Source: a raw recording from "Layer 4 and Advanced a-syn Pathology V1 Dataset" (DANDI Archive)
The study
Alpha-synuclein preformed fibrils, which seed Lewy-like aggregates, were injected into mouse primary visual cortex (V1), and neuronal calcium was imaged there in vivo months later. One set covers layer 4 (Scnn1a-Cre:GCaMP8s mice, 3-6 months after injection), the other an advanced stage (Thy1-jRGECO1a mice, 11-13 months).

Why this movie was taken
It is one of many runs in the advanced-stage set, collected to follow cortical activity; it was not chosen for what it shows and may be uneventful. It is a spontaneous activity run in live mouse 1218, 12 months after injection; the file does not say whether this mouse got fibrils or was a control. Two-photon imaging of jRGECO1a, a red calcium indicator in excitatory neurons that brightens when they fire; it does not label aggregates. Left: fluorescence, fixed contrast. Right: dF/F in the same field against each pixel's 30th percentile in this clip, black 0% to white +25%; fine speckle is noise, embossed edges are tissue motion. Raw frames 1286-1885 of 3000 at 10 Hz, 4 averaged per frame (0.4 s), 150 frames, 0-59.6 s; smoothed in time and space, which blurs brief events. Rigidly aligned (largest shift 0 px). Bleaching not corrected; scale and depth not given; the picture may be rotated or mirrored.

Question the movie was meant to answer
What spontaneous calcium activity, if any, occurs in this field during the minute, where and when, and is it shared between cells?

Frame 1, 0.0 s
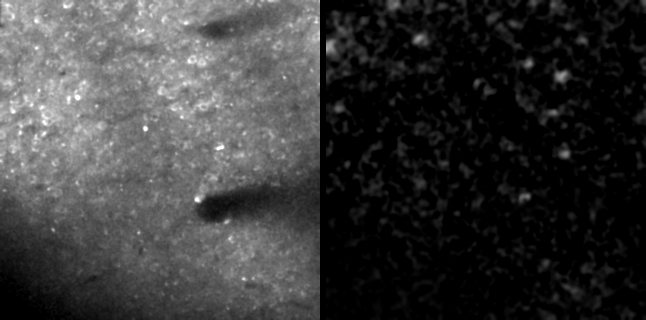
The excitatory neurons of this mouse's primary visual cortex are mostly quiet as the clip opens, with a few cells probably a little more active than their own baseline. Many cell bodies appear as small rings because jRGECO1a fills the cytoplasm and is sparse in the nucleus. The haze between them is neuropil, the packed dendrites and axons that also carry the indicator. The two dark tapering streaks are probably blood vessels, which hold no indicator and shade the tissue beneath them.

When a neuron fires, calcium enters through voltage-gated channels and jRGECO1a brightens within tens of milliseconds. As calcium is pumped out the signal halves in about 0.1-0.2 s in V1 of anaesthetised Thy1-jRGECO1a mice [PMC6181368], or 0.4 s after viral expression [PMC4846379]; averaging and smoothing stretch even a short burst here to roughly a second. A cell that is bright at rest is not necessarily firing: the compact, solid spots may be strongly expressing cells or indicator stored in lysosomes, as reported for jRGECO1a, including in Thy1 lines [PMC4846379, PMC6181368].

The dF/F map separates these cases. Only a handful of soma-sized patches rise modestly above the speckle, scattered rather than clustered, and the neuropil shows no common rise. One frame cannot tell a decaying transient from slow drift. The run asks whether cells fire alone or together without a stimulus; aggregates are unlabelled and this mouse's treatment is unknown.

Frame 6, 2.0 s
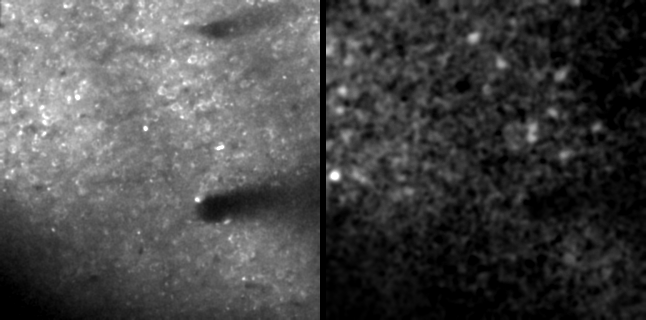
Individual excitatory neurons are firing in turn, and a weak regional signal now lies beneath them. The soma-sized patch between the two vessels, far from the brighter cell-rich side, climbs from 0.4 s, peaks around 0.8-1.2 s and is faint by 2.0 s. Two upper cells brighten together at 0.8-1.2 s and then fade, while a cell at the opposite edge appears only at 1.6 s and is the brightest by 2.0 s. These rises and falls last about a second, the width a short burst of spikes would have after this clip's smoothing, so the patches are probably transients rather than drift.

The neuropil lifts in the cell-rich half and keeps climbing there, to about 6% by 2.0 s, while the far and lower sides rise briefly, return to baseline by 1.2-1.6 s and then start up again. Summed activity in many dendrites and axons is the likely source, since a change in excitation or focus would not favour one side and then the other. The cells' staggered timing argues against a single population burst, although the paired cells may share input.

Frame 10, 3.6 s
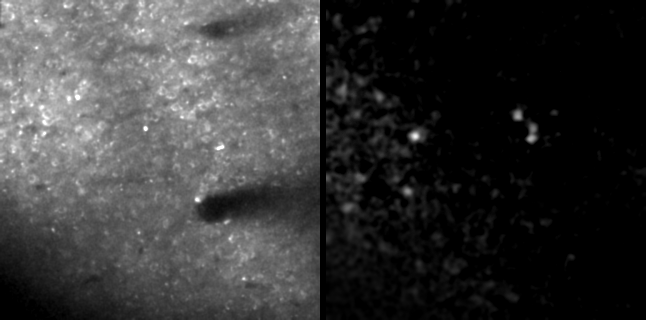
A scattered subset of excitatory neurons fires nearly together on a shared rise, and then most of the local network falls quiet. At 2.4 s the neuropil reaches its strongest level so far, as two touching somata between the vessels, a cell beyond them, one below the lower vessel and several on the cell-rich side brighten. The touching pair stays saturated at 2.8 s and fades by 3.6 s, which fits a burst of spikes followed by calcium clearance. This looks like a brief common drive recruiting few cells, so activity is more shared than the earlier staggered firing suggested.

Recruitment is not uniform: one cell on the cell-rich side peaks later, at 2.8-3.2 s, and another beside the pair emerges only at 3.2-3.6 s, as the others decay.

The neuropil falls first in the upper and far field, already by 2.8 s, and reaches baseline or below across most of the tissue at 3.2-3.6 s, lingering on the cell-rich side. A fall that crosses the field over about 0.8 s fits synaptic input and spiking being withdrawn region by region better than a movement or an excitation change, which would act everywhere at once.

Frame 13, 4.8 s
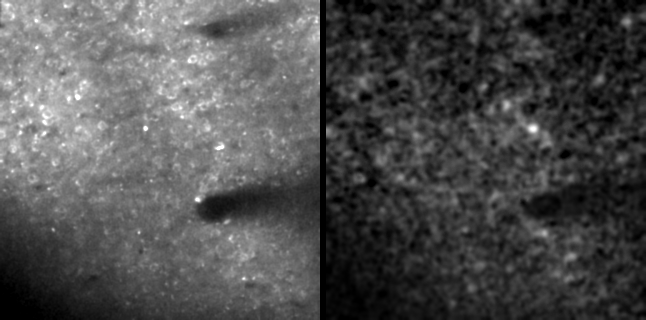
After a brief lull, the local network enters a second shared rise, again with only a few excitatory neurons standing out. The cells left from the last event fade through 4.0 s while the neuropil sits near or below baseline, lowest on the far side. The neuropil then lifts weakly at 4.4 s and sharply by 4.8 s, most in the central and lower field and now including that far side. This fits renewed synaptic drive or spiking spread across many dendrites and axons. The lower vessel stays dark, which argues against added stray light, but axial tissue movement remains possible.

The touching pair now separates: its upper member, nearly faded at 4.0 s, brightens from 4.4 s and is strongest at 4.8 s, while its partner does not recover. The two are therefore probably distinct neurons that shared one drive without being locked together. A different neighbour and a cell below the lower vessel also brighten, so the recruited subset appears to change between events.

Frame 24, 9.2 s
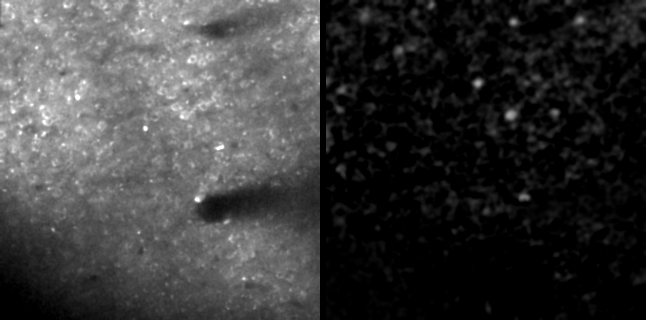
The network holds its second shared rise for more than three seconds, and the focus of activity moves across the tissue while different excitatory neurons fire within it. Neuropil is strongest in the lower far field at 5.2 s (about 10%, against 5% in the upper cell-rich region), spreads along the far side by 6.0 s, and peaks again at 7.6 s on the upper cell-rich side (about 9%) when the lower far field has dropped to 4%. Two successive regional drives, or one that travels, would explain this; a uniform optical change would not.

The upper cell of the touching pair peaks at 5.6 s, is weak at 6.4 s, and returns strongly at 7.2-7.6 s, which fits separate spike bursts. Its partner also brightens at 5.6-6.0 s, so it was recruited late. A cell at the outer edge of the cell-rich side stays saturated from 6.4 to 8.4 s, and one beside the upper vessel is bright from 5.6 to 8.0 s; both probably kept spiking. Others join late: one near the centre of the upper field peaks around 7.6-8.0 s, and a neighbour of the pair appears at 8.4 s.

Neuropil then falls first on the far and lower sides and nearly everywhere by 9.2 s, when a few somata still stand out.

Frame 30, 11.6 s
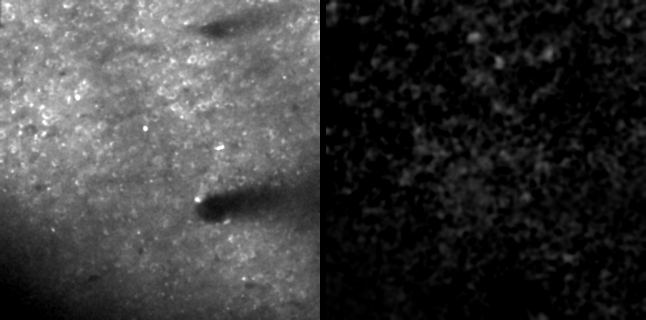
A third shared rise recruits another sparse group of excitatory neurons, but it lasts only about a second. One neuron near the upper vessel's tip leads, brightening sharply at 9.6 s while the neuropil is still low and fading by 10.4 s. From 10.0 s the neuropil lifts modestly; two cells on the cell-rich side and one below the lower vessel join, with more by 10.4 s. This group is partly familiar: the inner of those cell-rich cells, a weaker fringe neuron, the lower member of the touching pair and the cell below the lower vessel also fired together at 2.4-3.2 s. Their reunion across the field suggests shared input or connections rather than a local cluster. The cell below the vessel stays brightest through 10.8 s, so it probably fired a stronger burst.

By 10.8 s the neuropil collapses, a moment later below the lower vessel than elsewhere, and at 11.2 s the whole field lies about 4% below its usual low level, partly recovering by 11.6 s. jRGECO1a in Thy1 mice can halve its signal in 0.1-0.2 s [PMC6181368], so a pause in input and spiking across the tissue is fast enough to explain this. The cell below the vessel still stands out in the dip.

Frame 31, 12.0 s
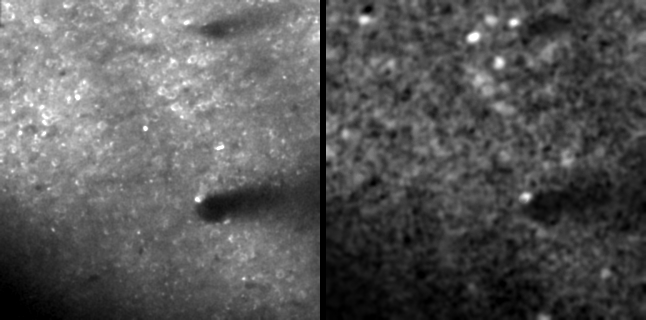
A fourth shared rise begins, the strongest so far, led by a few upper-field excitatory neurons. Two cells faintly raised at 11.6 s, while the neuropil was still low, are now near saturation, so they probably started firing before the wider signal lifted. The neuron at the upper vessel's tip and one at the upper edge of the cell-rich side are bright too, weaker neighbours brighten just below the leaders, and a cell well below the lower vessel joins, so recruitment is again sparse but widespread.

The neuropil climbs from baseline to about 6-9% across the field within 0.4 s. Synchronous input and spiking in many dendrites and axons is the best explanation. The rise is uniform enough that a change in excitation could add a part, but that would brighten the fixed bright structures as much as the neuropil, and they gain less than half as much.

The compact spot at the lower vessel's tip brightens beside a sharp edge, where a very small shift would look the same, so its firing is doubtful.

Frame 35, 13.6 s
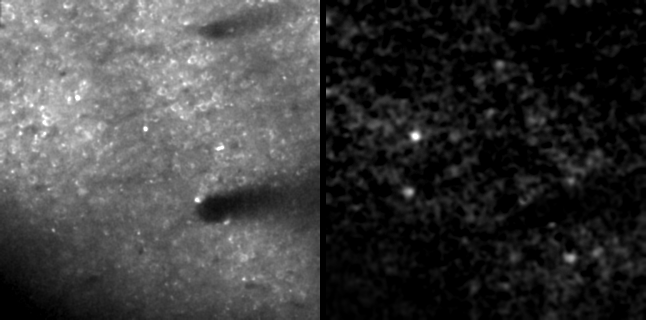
The fourth shared rise passes from the upper-field excitatory neurons to a different sparse set, then ends. The upper cells stay bright through 12.4 s; the one at the upper vessel's tip holds through 13.2 s, probably with continued spiking, and is gone by 13.6 s. As they fade, two neurons on the lower fringe of the cell-rich side and one below the lower vessel emerge at 12.8 s and strengthen by 13.2 s. These same three cells also fired together at 2.4-3.2 s and 10.4-10.8 s, so they look like a recurring group, with the lower far member lying well away from the other two. The upper of the two fringe cells remains near saturation at 13.6 s.

The neuropil peaks around 12.4 s and declines steadily over the next 1.2 s to within about 3% of baseline, lingering slightly below the lower vessel and already under baseline in the upper far corner. Waning input explains a decline of this pace. The late cells brighten against that fall, so they probably reflect real firing by delayed recruitment.

The lower vessel-tip spot fades with the neuropil and remains doubtful.

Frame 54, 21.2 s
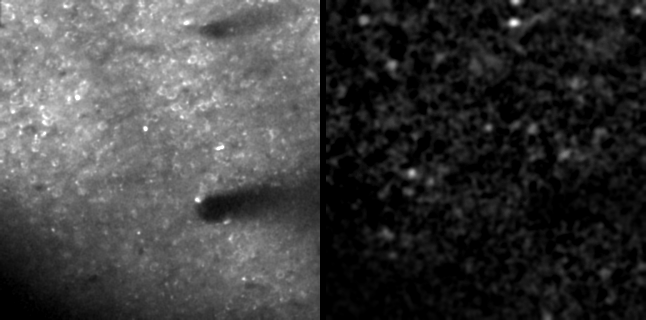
The network falls to a low state, rises once more at 15.2-15.6 s, and then excitatory neurons fire sparsely until activity strengthens again at 20.0-20.8 s. The upper fringe cell is still bright at 14.8 s while much of the field is at or below baseline, and it stays above its surroundings until about 18.4 s, so it probably kept spiking or burst repeatedly. At 15.2 s neuropil lifts by about 4%, most on the cell-rich side, as a close neighbour of that cell and others nearby join; it is fading by 16.0 s.

At 16.8-18.8 s a few scattered cells brighten against a low background, including one between the vessels that lasts about three seconds and different ones below the lower vessel in turn, so some firing needs no field-wide rise.

A lower fringe neuron leads the next event from 19.2 s. At 20.0-20.4 s neuropil rises to about 8% in the upper cell-rich region but only 2-3% on the far side, and an upper-edge neuron and then a small upper group saturate. By 21.2 s these are weaker and another fringe neuron is bright, so recruitment again shifts. The neuron at the upper vessel's tip brightens at 20.8-21.6 s, as it did at 9.6 and 12.4 s; faint streaks along the vessel appear at 21.2 s, but its repeated compact transients support real firing.

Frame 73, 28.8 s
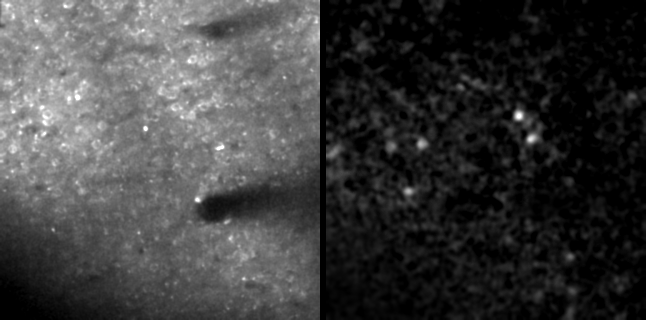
Excitatory neurons return to a low state, pass through another regional rise, then fire in small scattered groups. At 22.0-22.4 s almost no soma stands out. At 23.6 s a cell beyond the lower vessel brightens, and an upper cell-rich neuron is faintly raised while the surrounding neuropil is still weak. That upper neuron saturates at 24.4 s, and by 24.8 s the neuropil is slightly strongest around it as several nearby cells and one at the outer edge join, which fits shared drive favouring this region. A thin curved streak there could be an active dendrite or a motion edge.

The same upper neuron is lost by 25.2 s and saturates again at 26.4 s although the neuropil has mostly fallen, so it burst a second time. Two neurons on the far side are also bright then, and all three are lost by 27.6 s, while an upper-central neuron is bright from 26.8 to 28.4 s.

At 28.8 s two neighbouring neurons between the vessels brighten along with a few fringe cells, with neuropil raised only on the lower cell-rich side. The two are the lower cell of the early touching pair and the neighbour that followed it at 3.2-3.6 s, and one of the fringe cells was active with them at 2.4-3.2 s. The return of the same neurons makes shared input likelier than coincidence.

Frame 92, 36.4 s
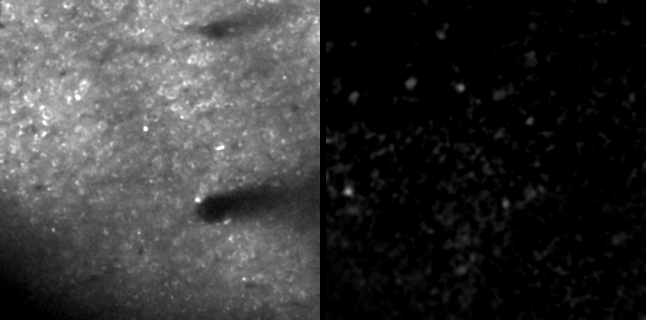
Excitatory neurons keep firing in sparse sets while two more field-wide rises come and go. The group that appeared at 28.8 s peaks at 29.2 s and is joined by the cell below the lower vessel that fired with it at 2.4 and 10.4 s, so this looks like a recurring ensemble spanning the field. By 31.2 s the neuropil lifts almost everywhere, with only a few somata standing out: one in the upper cell-rich region, one beyond the lower vessel, and the lower member of the pair between the vessels. As the field falls, an outer-edge neuron saturates at 32.0 s. By 32.8 s nearly everything is below baseline.

At 34.0 s the neuropil is up again and two distant neurons saturate. One is the fringe cell already active at 28.8 s; the other, in the upper-central field, stays raised on the dark background at 35.2 s and 36.4 s, so it probably kept spiking or fired again. Several other neurons brighten at 36.0-36.4 s without a strong shared rise.

The first rise starts below an upper strip that stays at baseline: the boundary is nearly horizontal, graded, and holds its place from 28.8 to 30.4 s before the strip catches up at about 31 s. So lasting a difference is unlikely to be one scan-timed disturbance; the upper field probably joined late, though I cannot name an anatomical border.

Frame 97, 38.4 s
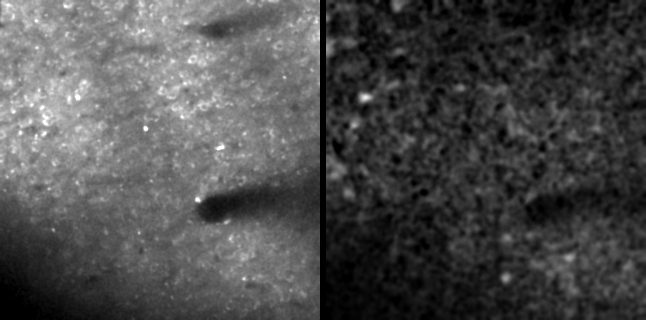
Excitatory neurons pass from the scattered firing at 36.4 s into another field-wide rise, and the cells that stand out change as it proceeds. Most of the earlier somata fade by 36.8 s, while one upper-central neuron stays visible through 37.6 s. Neuropil lifts almost everywhere at 37.2 s, when several more upper-central cells and one well below the lower vessel brighten. The latter peaks around 37.6 s but remains clearly above its surroundings at 38.4 s, longer than one short burst would leave it, so it probably fired repeatedly.

One neuron in the cell-rich region appears at 37.6 s and saturates at 38.0 s while the neuropil weakens, so its rise is probably real firing rather than the shared background. It remains bright at 38.4 s as a close neighbour strengthens, perhaps through common input.

By 38.4 s neuropil rises again, to about 8% beyond the lower vessel with a few weak somata there, against 4-5% in the upper field. A rise with its own regional focus, different from the one at 37.2 s, fits local drive better than a change of excitation across the field.

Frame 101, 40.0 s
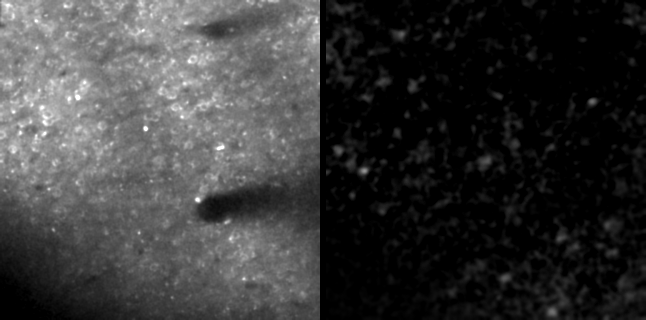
The field-wide rise peaks and then gives way to a low state, while excitatory neurons hand over activity in short, staggered bursts. The cell-rich neuron that was brightest at 38.4 s is lost by 38.8 s, just as neuropil peaks and two distant neurons stand out: one upper-central, the same cell that was active from 34.0 to 37.6 s, and one beyond the lower vessel. The upper-central cell stays bright at 39.2 s as the background falls and is nearly gone at 39.6 s, which fits a brief burst followed by calcium clearance.

Neuropil beyond the lower vessel reaches about 10%, roughly twice the level of the upper field, as its neuron fires, so local drive there is likely.

Several cells outlast the fall. Two near the field edge beyond that vessel and a small upper cell-rich group are visible at 39.2-39.6 s. By 40.0 s almost everything is near or below baseline, with only weak, scattered somata left. A cell well below the vessel, lost at 39.2 s, faintly reappears, perhaps from a few further spikes.

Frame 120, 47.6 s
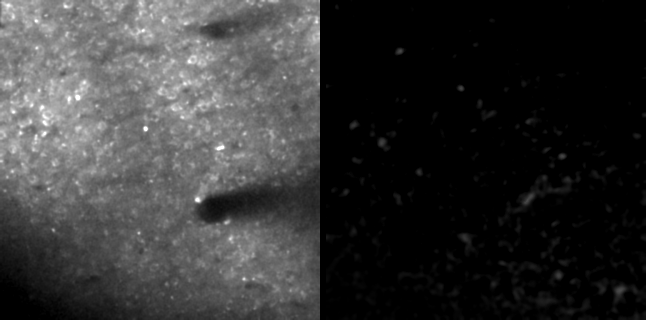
Excitatory neurons pass through one brief field-wide rise, then settle into a mostly low state in which a few cells stay active for several seconds. One neuron in the cell-rich region, which also fired at 38.0-38.4 s, brightens from 40.4 s and saturates at 40.8-41.2 s as neuropil lifts by about 3%. It weakens but stays bright as the background collapses at 42.0-42.4 s, then strengthens again to its highest level at 43.2 s and fades by 44.0-44.4 s, so it fired at least two strong bursts. The second coincides with a small rise, mostly in the upper and far field, in which a lower fringe neuron also joins.

Two nearby upper-central neurons stand out at 42.4 s against the low background and persist through 46.4 s. This is too long for one short burst, so they probably kept spiking or burst repeatedly. The lower, already active at 38.8 s, is stronger at 43.2-44.0 s, the upper at 46.4 s, which suggests overlapping input without locked firing.

Neuropil is near baseline at 45.2-46.4 s, and by 47.6 s most somata are faint. A streak along the lower vessel's upper edge then suggests a small tissue shift or vessel-wall movement, adding to doubt about firing at its tip.

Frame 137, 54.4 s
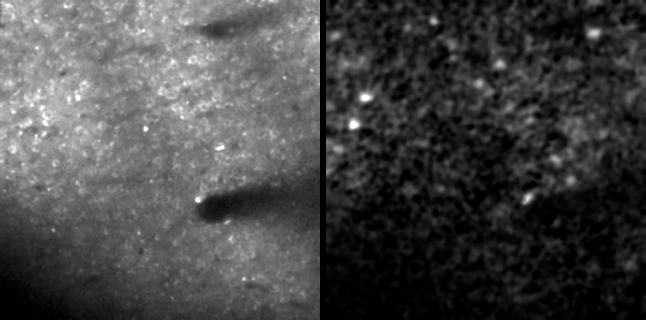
Excitatory neurons keep firing in small, changing sets through one broad rise and a lull, then enter another uneven rise. At 48.4 s the neuropil lifts almost everywhere and is easing by 48.8 s; an upper cell-rich neuron already faintly raised at 47.6 s saturates, so its firing probably preceded the wider signal. By 50.0 s those cells have faded, while one neuron far below the lower vessel is bright alone.

At 51.2 s a lower fringe neuron with a weaker neighbour, an upper-central neuron and a distant one between the vessels are bright. Most remain, weaker, at 52.0 s as the background collapses, which fits decaying calcium after real bursts.

Neuropil at 53.2 s is strongest below the lower vessel, evens out by 54.0 s, and at 54.4 s is strongest above it while the lower region has fallen. A focus that moves over about a second fits shifting drive. Two neighbouring cell-rich neurons, the same two that followed each other at 38.0-38.4 s, saturate together at 54.4 s, which makes common input more plausible, along with one beside the upper vessel. The lower vessel-tip spot also brightens, but its streaked shape and a small tissue shift leave it doubtful.

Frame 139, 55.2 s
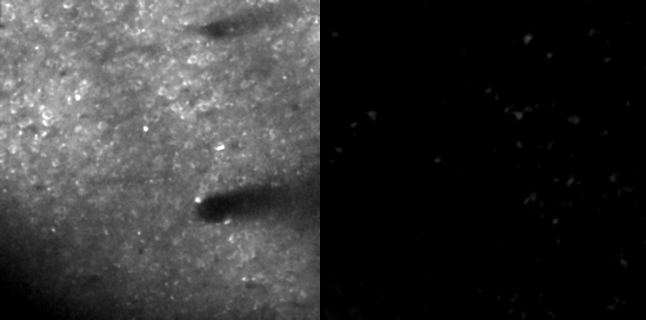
The excitatory neurons' shared rise ends abruptly, and within 0.8 s the whole field falls to a low state. At 54.8 s the neuropil is already mostly at baseline, going first below the lower vessel, while several somata outlast it. The two neighbouring cell-rich neurons decay unequally: the upper dims clearly, while the lower stays bright. They may have shared a drive, but the lower one probably fired a stronger or later burst. Two cells at the outer edge of that side hold or slightly gain brightness against the falling background, so their firing probably continued briefly.

By 55.2 s the neuropil lies 3-4% below its usual low level and only faint, scattered patches remain. Published half-decays of 0.1-0.2 s in Thy1-jRGECO1a mice [PMC6181368] allow a loss this fast, so a pause in input and spiking across the tissue is a sufficient explanation. The somata are not wiped out with the background: the lower cell-rich neuron and the outer-edge cells are still about 5-7% above their own surroundings, as decaying transients should be. The lower vessel-tip spot fades with everything else, so its origin remains unresolved.

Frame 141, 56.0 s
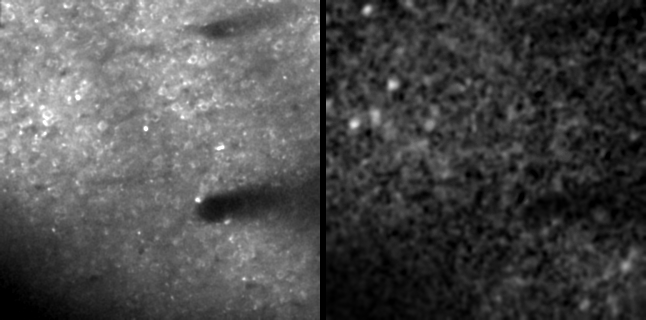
The local network leaves its low state within 0.8 s, and a few excitatory neurons lead the field-wide rise. At 55.6 s two cell-rich neurons stand out while the surrounding neuropil is still near or below baseline, so they probably fired before the wider signal lifted. By 56.0 s the upper one is near saturation. The lower has gained little beyond its rising background, while its outer neighbour has become very bright; that neighbour is the lower cell of the pair that fired at 54.4 s, so it is bursting again within two seconds. A neuron at the upper field edge also brightens, which fits staggered spike bursts in a small group that may share input.

Neuropil lifts first beyond the lower vessel at 55.6 s, then to about 4-6% everywhere by 56.0 s. Returning synaptic drive and spiking, beginning in one region and spreading, explains this best. The lower of the two leading cells was already raised above its surroundings during the dip at 55.2 s, which supports its early start.

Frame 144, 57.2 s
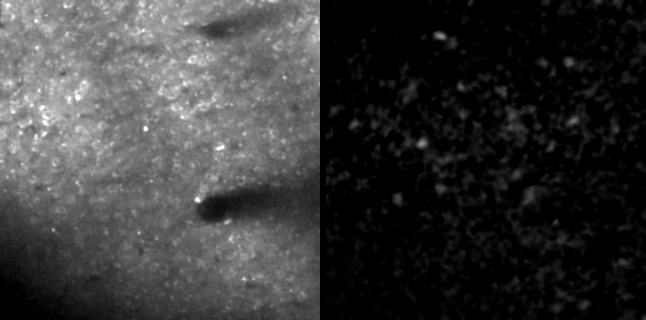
The excitatory neurons' shared rise lasts only about a second, and activity passes from the leading cells to a second staggered set as the field returns to a low state. The upper cell-rich neuron and the lower one are already weakening at 56.4 s, while their outer neighbour saturates, stays bright at 56.8 s and is faint by 57.2 s. Two fringe neurons, an upper-field spot and a cell just below the upper vessel emerge from 56.4 s. The upper-field spot strengthens at 56.8 s although the neuropil is by then back near baseline, so it probably reflects real firing, though its elongated shape leaves a process or small shift possible.

At 57.2 s one fringe neuron has dimmed much less than the outer neighbour. Uniform dimming cannot explain that difference; later or continued spiking probably contributes. The faint, diffuse patch at the lower vessel's tip remains doubtful, since it lies on the vessel edge.

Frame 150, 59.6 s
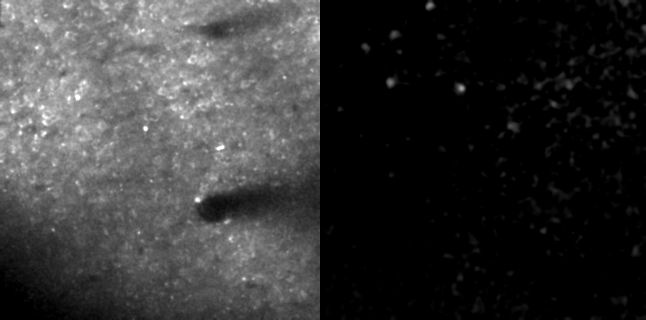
The excitatory neurons pass through one last shared rise and then hand activity to a small upper group as the clip ends. Almost everything is quiet at 57.6 s. At 58.0 s an upper-central neuron and cells in the far corner beyond the lower vessel are already faintly raised, before neuropil lifts sharply at 58.4 s, most on the far and lower sides. The corner cells fade by 59.2 s, whereas the upper-central neuron is still bright at 59.6 s, so it probably kept spiking, as it did from 42.4 to 46.4 s. Two adjoining somata between the vessels strengthen at 58.8 s, and the lower decays more slowly.

As the background collapses, several upper cell-rich neurons emerge: one is bright at 58.8-59.2 s and fades, while two others strengthen by 59.6 s. Brightening against that fall supports real, staggered firing.

Neuropil now lingers on the far side, the opposite of 9.2 s, so the decline has no fixed direction. Over the minute, sparse firing is partly shared between cells, some neurons return together, and the field-wide signal moves between regions as neural activity would, although a small optical share is not excluded.

